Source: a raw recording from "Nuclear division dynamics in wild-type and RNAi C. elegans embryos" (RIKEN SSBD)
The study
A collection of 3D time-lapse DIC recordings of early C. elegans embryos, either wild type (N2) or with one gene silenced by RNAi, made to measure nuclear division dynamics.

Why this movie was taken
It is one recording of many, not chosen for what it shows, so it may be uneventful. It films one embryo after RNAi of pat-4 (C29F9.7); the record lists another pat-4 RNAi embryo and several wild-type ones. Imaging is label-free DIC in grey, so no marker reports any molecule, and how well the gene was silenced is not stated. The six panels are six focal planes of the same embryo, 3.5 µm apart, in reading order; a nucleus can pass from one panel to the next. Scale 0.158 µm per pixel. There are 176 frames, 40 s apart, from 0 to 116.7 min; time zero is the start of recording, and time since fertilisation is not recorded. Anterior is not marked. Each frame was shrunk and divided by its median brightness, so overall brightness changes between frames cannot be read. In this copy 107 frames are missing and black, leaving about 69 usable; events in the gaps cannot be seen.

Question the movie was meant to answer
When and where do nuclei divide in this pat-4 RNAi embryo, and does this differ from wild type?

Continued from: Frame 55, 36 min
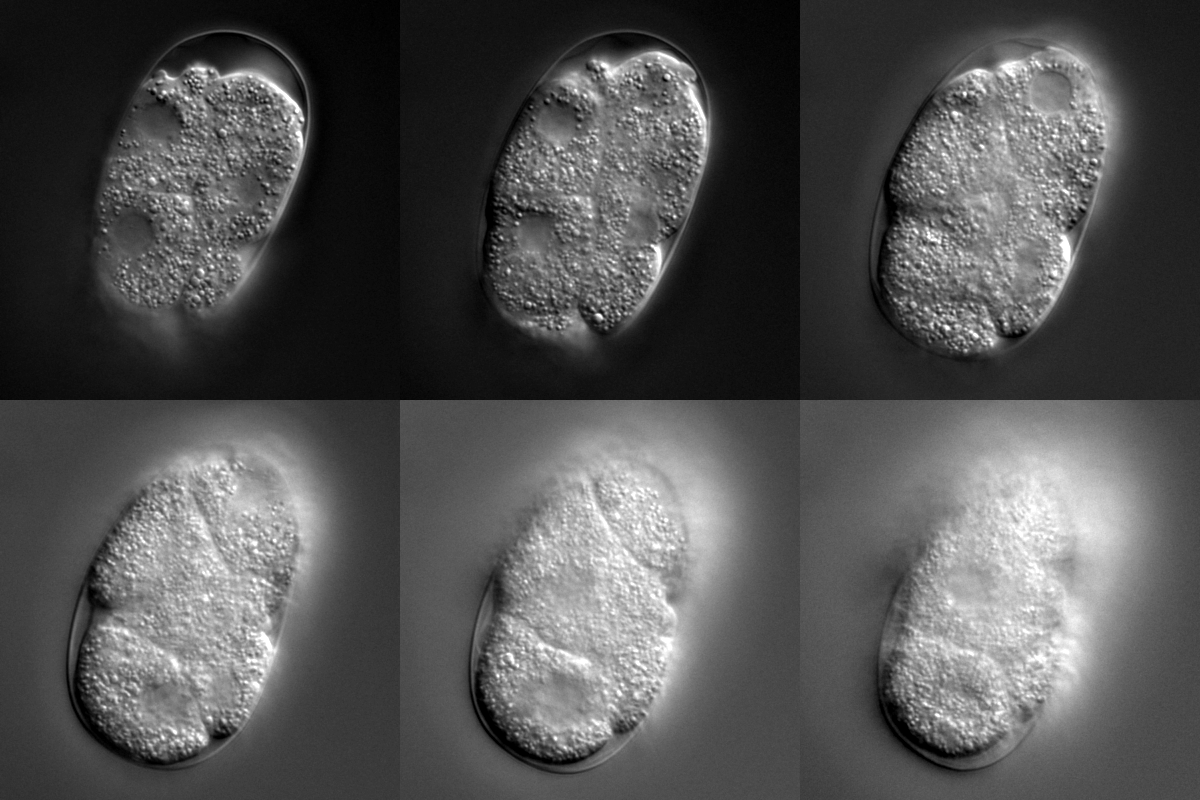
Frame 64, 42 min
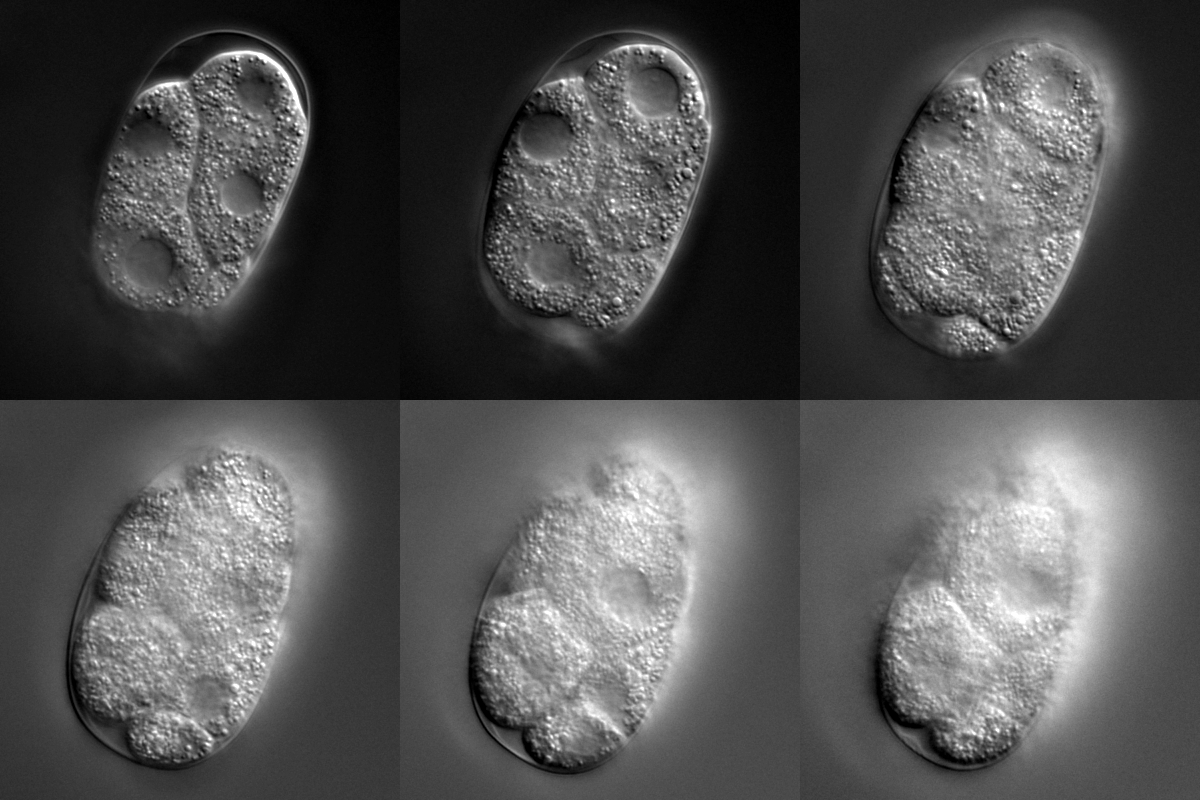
P2 divides last, bringing the embryo to about eight cells and preserving the wild-type order: the AB cells, then EMS, then P2. At 37 min P2 was rounded with a broad granule-poor centre, fitting mitosis. By 38 min a furrow begins to cut off a small cell at the posterior tip, and by 42 min this cell stands apart from its much larger sister. The small cell is probably P3 and the large one C. P3 lies beside E on the presumed ventral side; in wild type, P2's polarity reverses, probably through signals from EMS, to place P3 there.

EMS's furrow also deepens by 37 min, supporting its earlier division, and MS and E now have round nuclei. The four AB nuclei have swollen into crisp interphase discs. MS and an anterior AB cell rise in the stack while E appears deeper and the deep AB nucleus shifts ventrally, so cells rearrange, perhaps with some rolling. No pat-4 division defect is evident.

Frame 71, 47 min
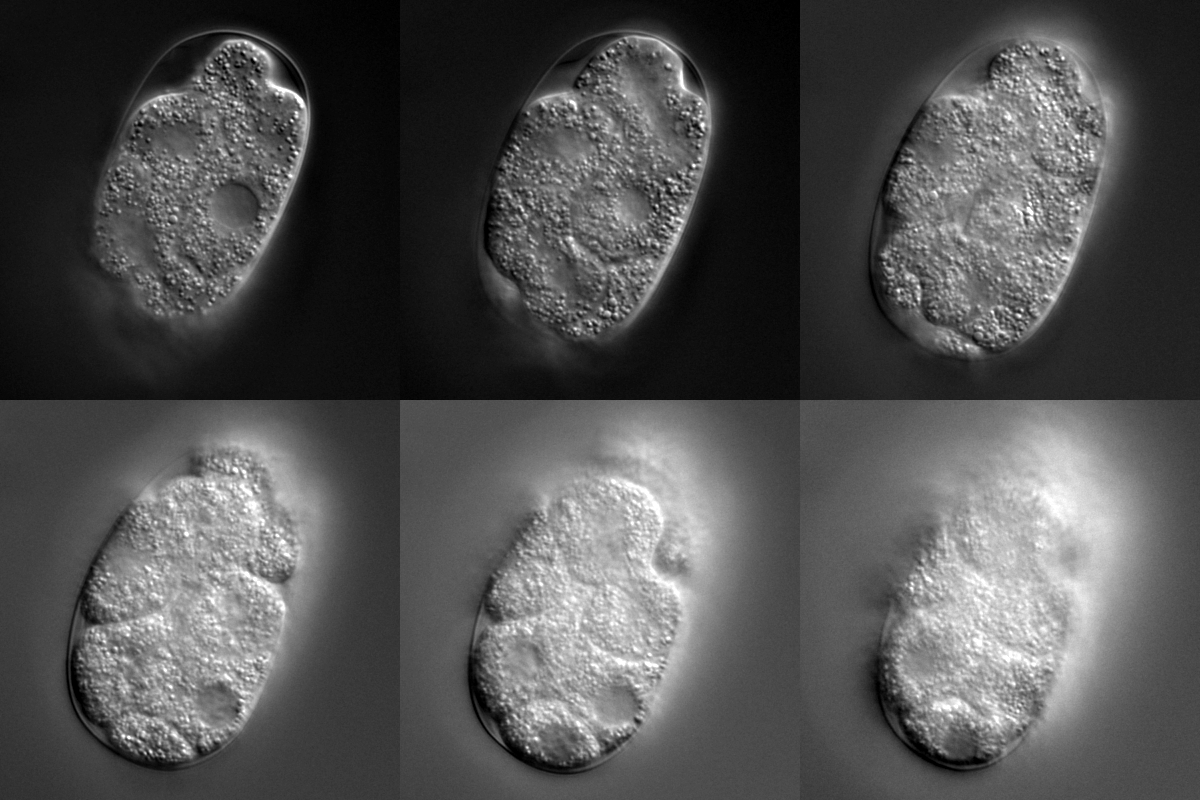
The four AB-descended cells enter their next division together, while the MS, E, C and P3 cells remain in interphase. AB nuclei are still crisp at 43 min and fade at 44 min; by 47 min granule-poor streaks and patches, probably spindles or asters, have replaced them, so envelope breakdown falls in the gap. New notches cut the anterior AB cell, and rounded lobes separate in the deeper planes, so cytokinesis is under way in at least some cells. Not every daughter can be traced, so I cannot confirm that all four have divided. Mitotic cortical stiffening, driven by actomyosin, probably makes these cells round up and bulge.

MS and E keep intact nuclei, as their slower cycles predict. C and P3 have now completed telophase: a small C nucleus appears from 44 min, and P3's is evident by 47 min.

The near-synchrony of the AB cells and their lead over the P1-derived cells match wild type, with no pat-4 delay evident.

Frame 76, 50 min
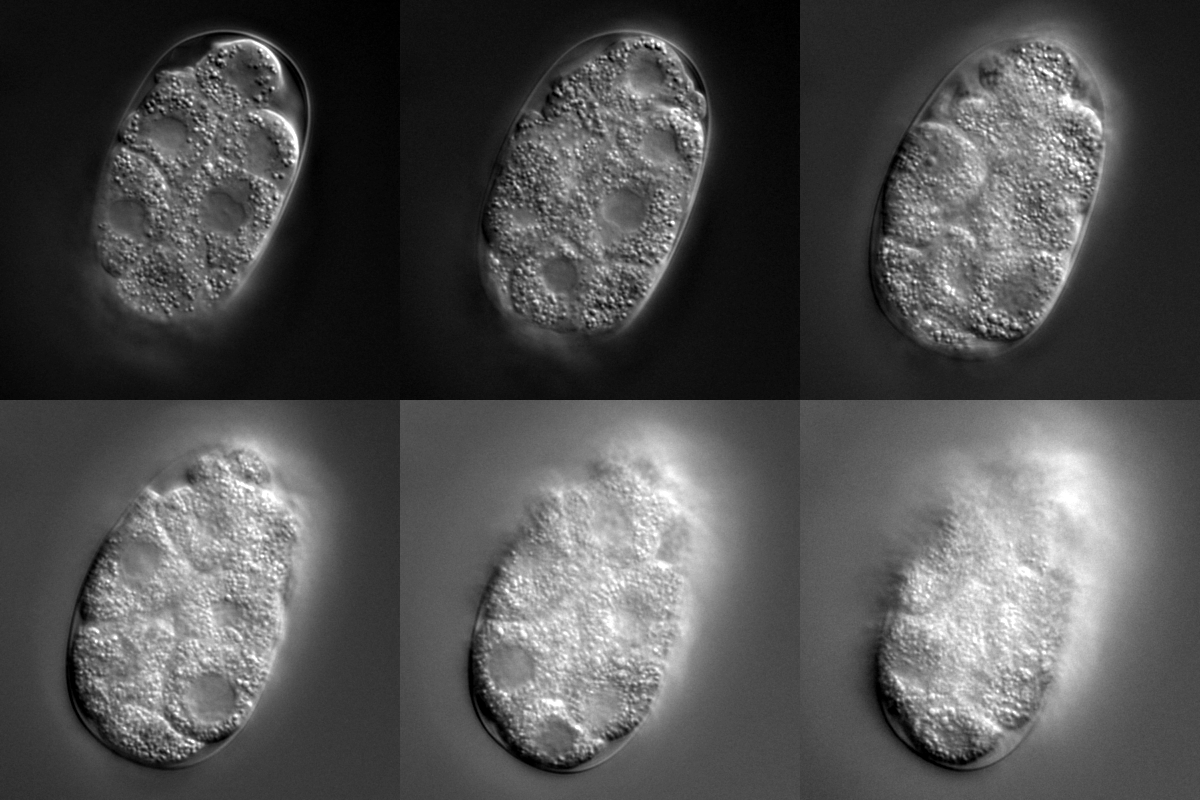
The AB-descended cells finish their division and return to interphase, bringing the embryo to about 12 cells. The spindle or aster patches of 47 min have given way to round nuclei, some already crisp and others deeper and fainter. The bulging anterior cell has resolved into two, one at the tip and one behind it along the presumed ventral flank, each with its own nucleus. Further nuclei lie along the dorsal side and at mid-depth. I can distinguish roughly eight, which supports division of all four AB cells, although the deepest ones are uncertain.

MS, E, C and P3 remain undivided with intact nuclei. E's and C's have enlarged markedly, probably by nuclear import as they progress through interphase; P3's stays small, as expected in its smaller cell.

Most lobes flatten against their neighbours and the dorsal-posterior gap narrows, probably as mitotic tension relaxes and adhesion widens the contacts. The order still matches wild type.

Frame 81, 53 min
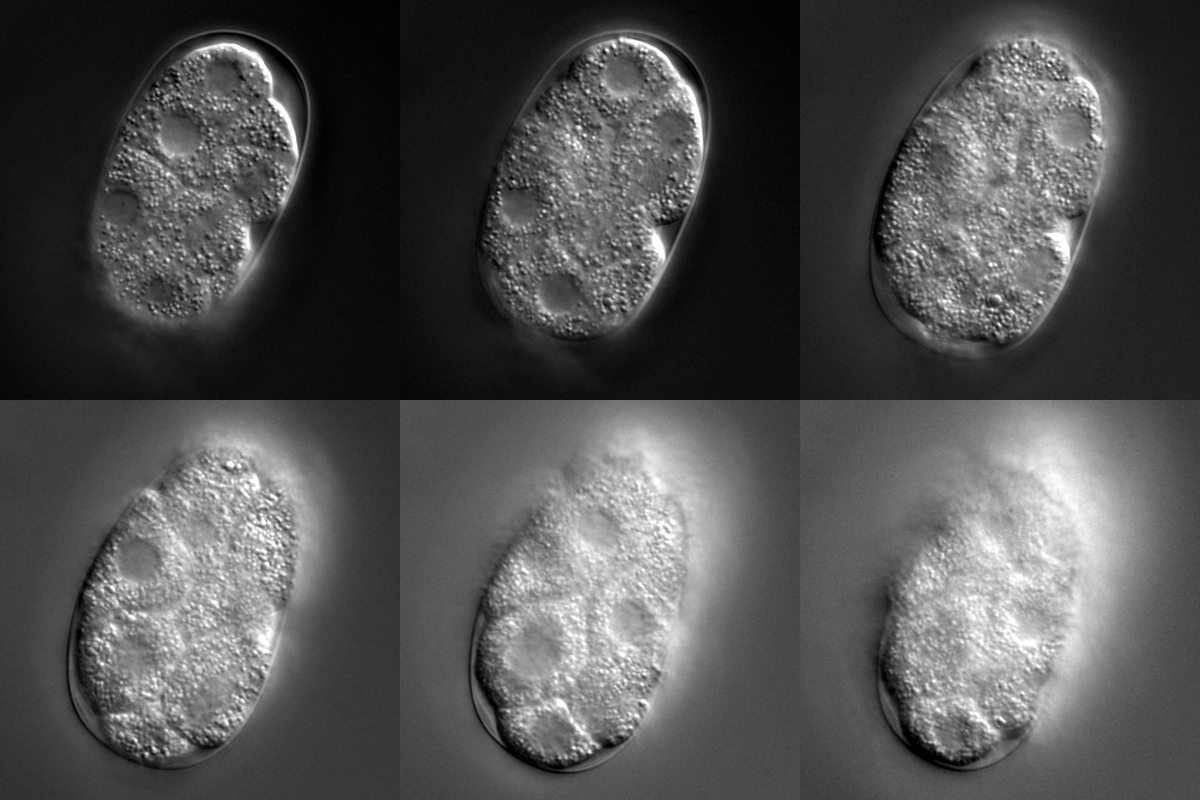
MS enters and probably completes anaphase, the first P1-derived cell to divide in this round. Its large nucleus, still intact at 50 min, is replaced by 52 min by an oblique granule-poor band, most likely the spindle. By 53 min the band has given way to separate faint clearings. A sharp notch has also opened in the ventral surface there, either MS's furrow or its border with E deepening as the cells round up, so I cannot yet confirm two MS daughters.

E follows closely: its nuclear disc, crisp at 50 min, blurs as the cell bulges beside the notch, suggesting late prophase or envelope breakdown. C's nucleus keeps swelling and P3 stays undivided, so MS, then E, ahead of C and P3 is the wild-type order.

The eight or so AB nuclei become larger and clearer while their cells flatten together anteriorly, supporting completed division and a shared interphase. No pat-4 defect is evident.

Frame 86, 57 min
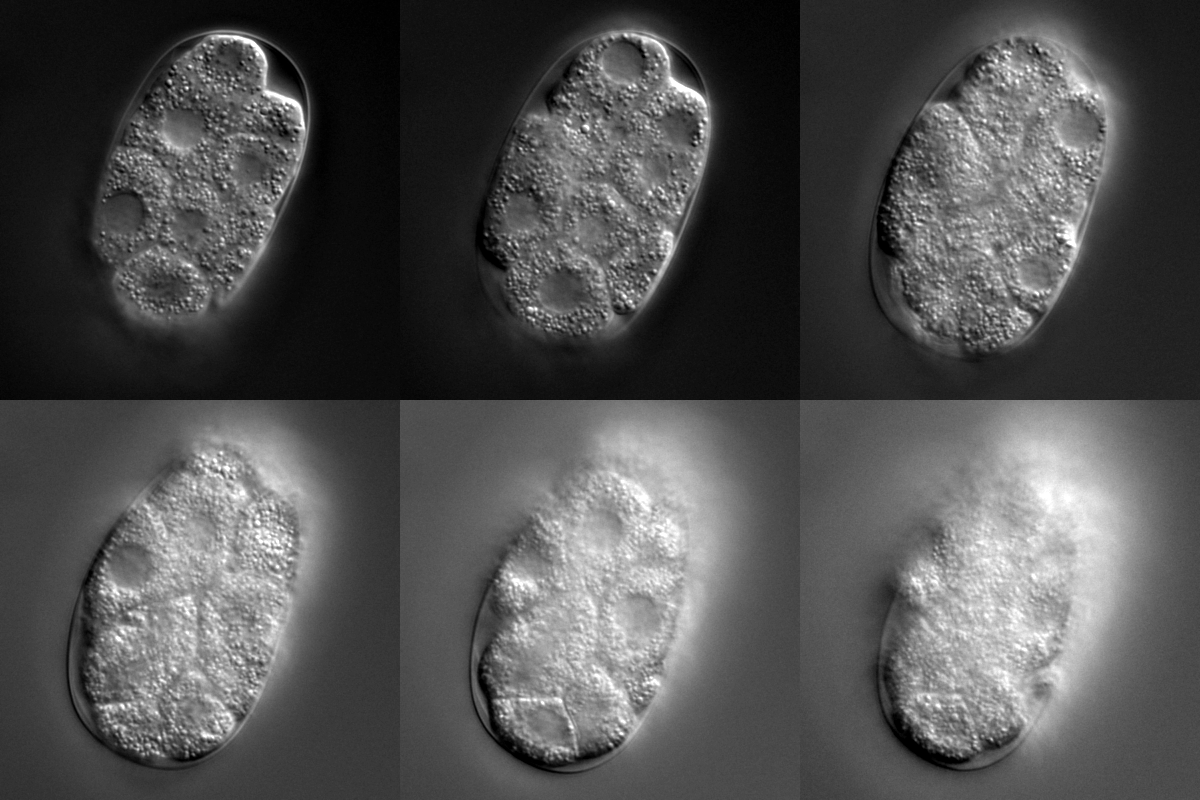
C enters mitosis while MS, and probably E, complete theirs. C's very large nucleus, crisp at 53 min, is paler by 55 min and gone by 57 min, leaving an indistinct clearing and streaked yolk. Its envelope has therefore probably broken down and a spindle is forming; no furrow is visible.

The two ventral clearings from MS sharpen into round nuclei and move apart, as expected in telophase. They lay on either side of the 53 min notch, which closes by 57 min, supporting it as MS's furrow, with the daughters then adhering side by side. E's blurred nucleus is replaced by distinct clearings, one near the ventral surface and one deeper beside P3, probably Ea and Ep. That would make about 14 cells.

P3 keeps an intact nucleus, and the visible AB nuclei remain in interphase, some still swelling. Several AB cells bulge apart, deepening anterior notches, perhaps through rising cortical tension. MS and E before C, with P3 waiting, matches the wild-type order.

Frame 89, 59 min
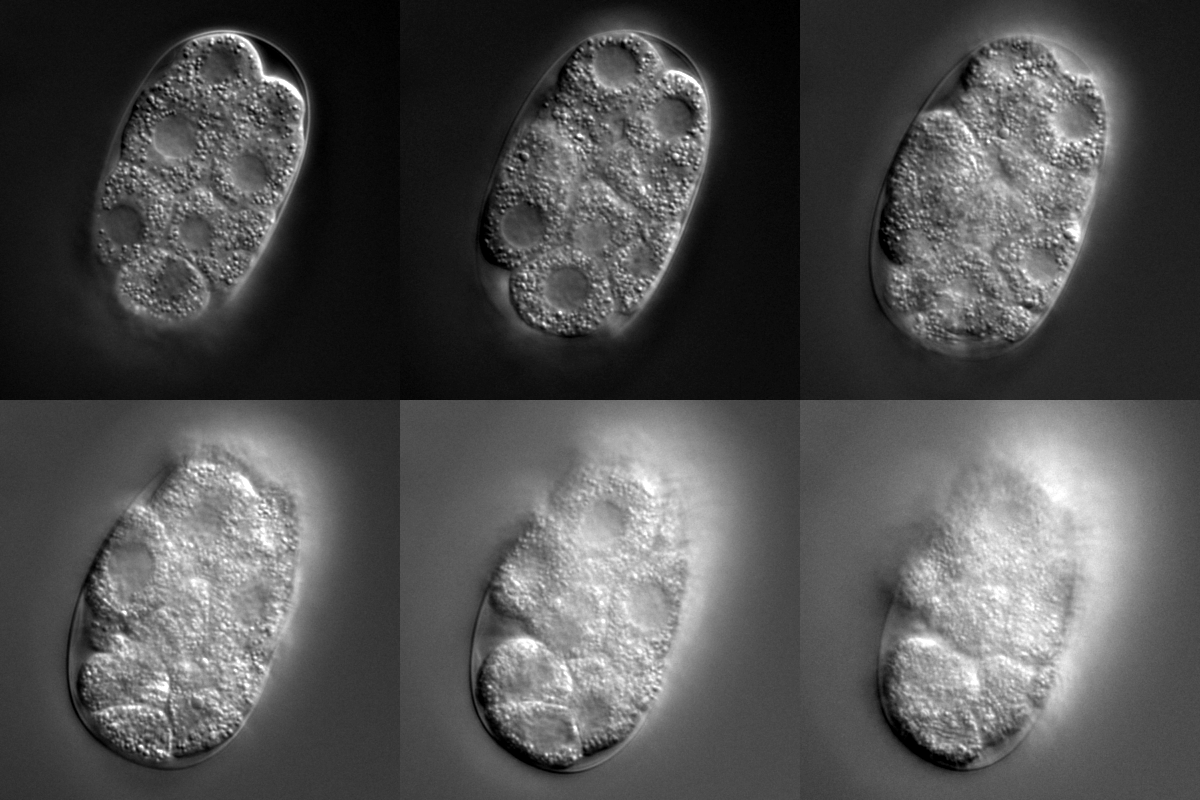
C has probably divided: a furrow now separates a rounded posterior cell beside P3 from cytoplasm further forward, where the dividing C cell occupied the deeper planes at 57 min. A wide notch opens on the dorsal side, and the boundary runs from it to the junction with the neighbouring E-lineage cell. Faint granule-poor areas on both sides fit re-forming nuclei or asters, so the daughters are probably Ca anteriorly and Cp against P3, in telophase, with about 15 cells in all. Mitotic rounding of C against its neighbour could also open the notch, but the rounded cell is much smaller than C was. RhoA-driven actomyosin probably both constricts the furrow and stiffens the new cell's cortex.

P3 remains undivided, with a visible, somewhat faint nucleus. The visible AB nuclei are still in interphase, and the probable MS daughters' nuclei sharpen in the upper planes. MS and E, then C, with P3 still waiting, again matches wild type.

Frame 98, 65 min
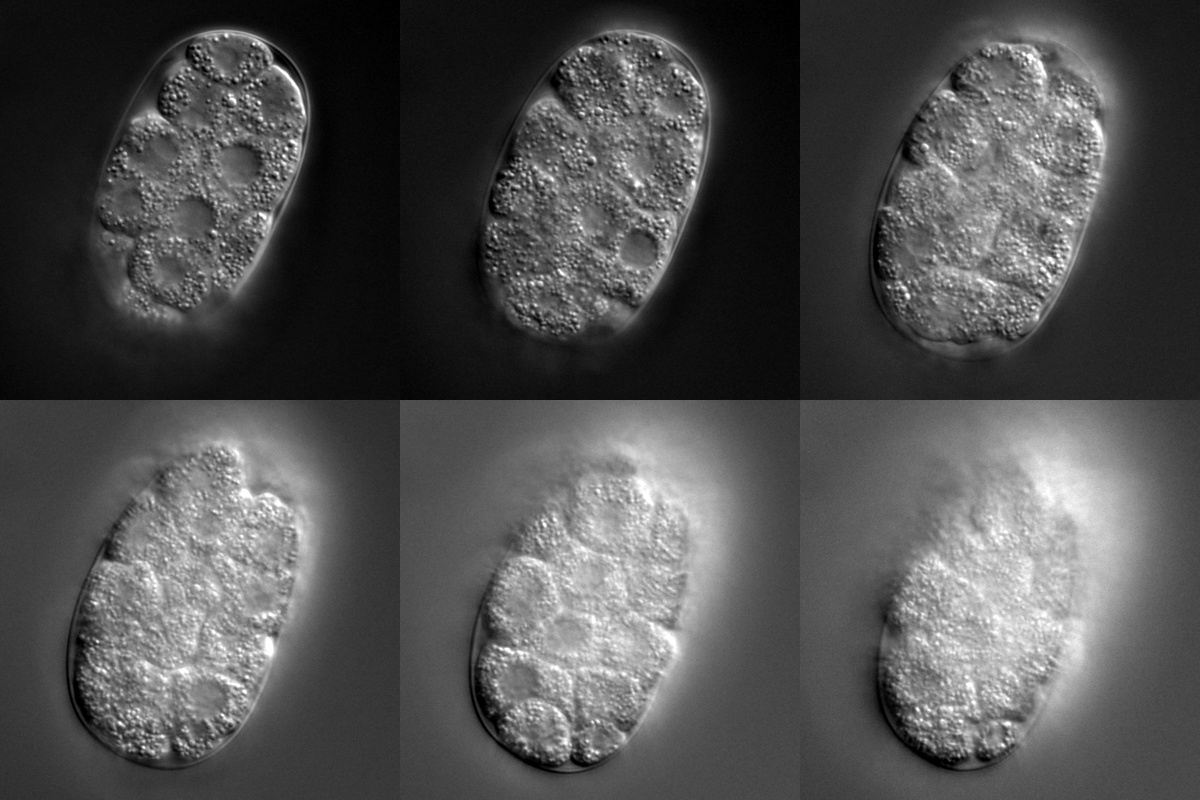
The AB lineage goes through another nearly synchronous division, raising the embryo to roughly 24 cells. At 60 min the traceable AB nuclei were still large interphase or prophase discs. By 62 min at least one, in a dorsal-posterior cell, has lost its disc while others remain intact, so the round is just starting. By 65 min smaller, fainter nuclei have replaced them in smaller, rounder lobes along the dorsal and anterior flanks, fitting telophase or early interphase. Most spindles and furrows fall in the gap, and I cannot trace all eight pairs of sisters. This round follows the last by about 17 minutes.

The probable MS daughters do not divide; their nuclei grow larger and crisper in the upper planes. A crisp nucleus near the ventral surface, probably an E daughter's, rises in the stack. Clearings in the two posterior-dorsal cells support C's division.

P3 has probably divided too. Its nucleus is discernible at 60 min, gives way to a broader clearing at 62 min, and by 65 min a new cleft at the posterior tip separates a very small cell, with its own clearing, from a larger one. The small cell, next to an E daughter, is probably P4 and the larger one D. AB cells and P3 dividing ahead of the MS and E daughters matches wild type.

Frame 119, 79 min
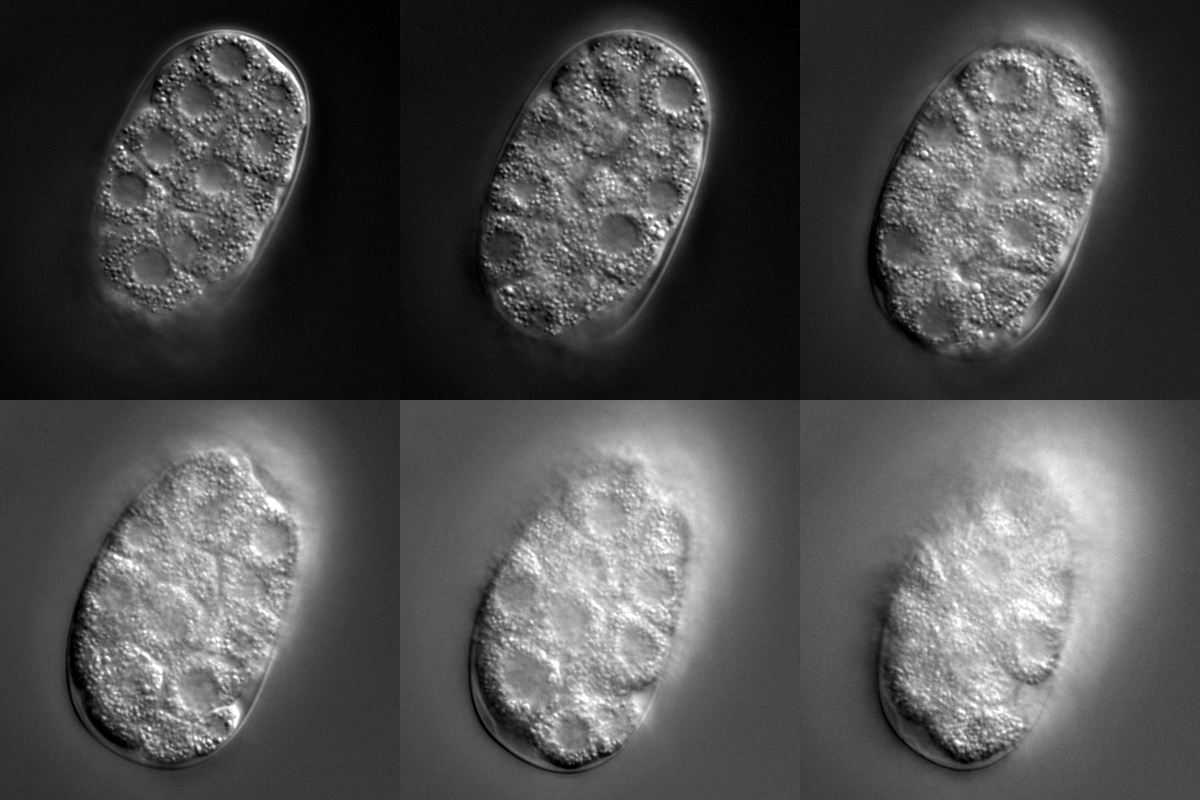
The embryo knits into a more compact mass and is probably starting gastrulation. At 69 min the AB cells are in interphase, and at 79 min their dorsal nuclei lie in nearly the same places but crisper, with the notches between cells closed. The AB lineage therefore shows no clear sign of another round, about 15 minutes after the last.

The two large nuclei of the probable MS daughters stay intact to 71 min, then give way by 79 min to smaller nuclei and faint clearings among new boundaries. These cells have probably divided within that gap of about seven minutes, giving about 26 cells.

The probable E daughters keep large, undivided nuclei. One of them moves inward: its centre lies about 7.5 µm beneath the nearest surface at 69–71 min and about 10 µm at 79 min, while a dorsal AB nucleus stays at 6 µm, so simple rolling is an unlikely explanation. In wild type, Ea and Ep begin to internalise at the 26-cell stage (PMC3583717), after a prolonged cycle, by myosin-driven apical constriction. Neither constriction nor covering by neighbours is visible here.

The small posterior cell, probably P4, keeps its own nucleus at 69 min, strengthening the case that P3 divided. C-daughter division is unclear, and no pat-4 defect is evident.

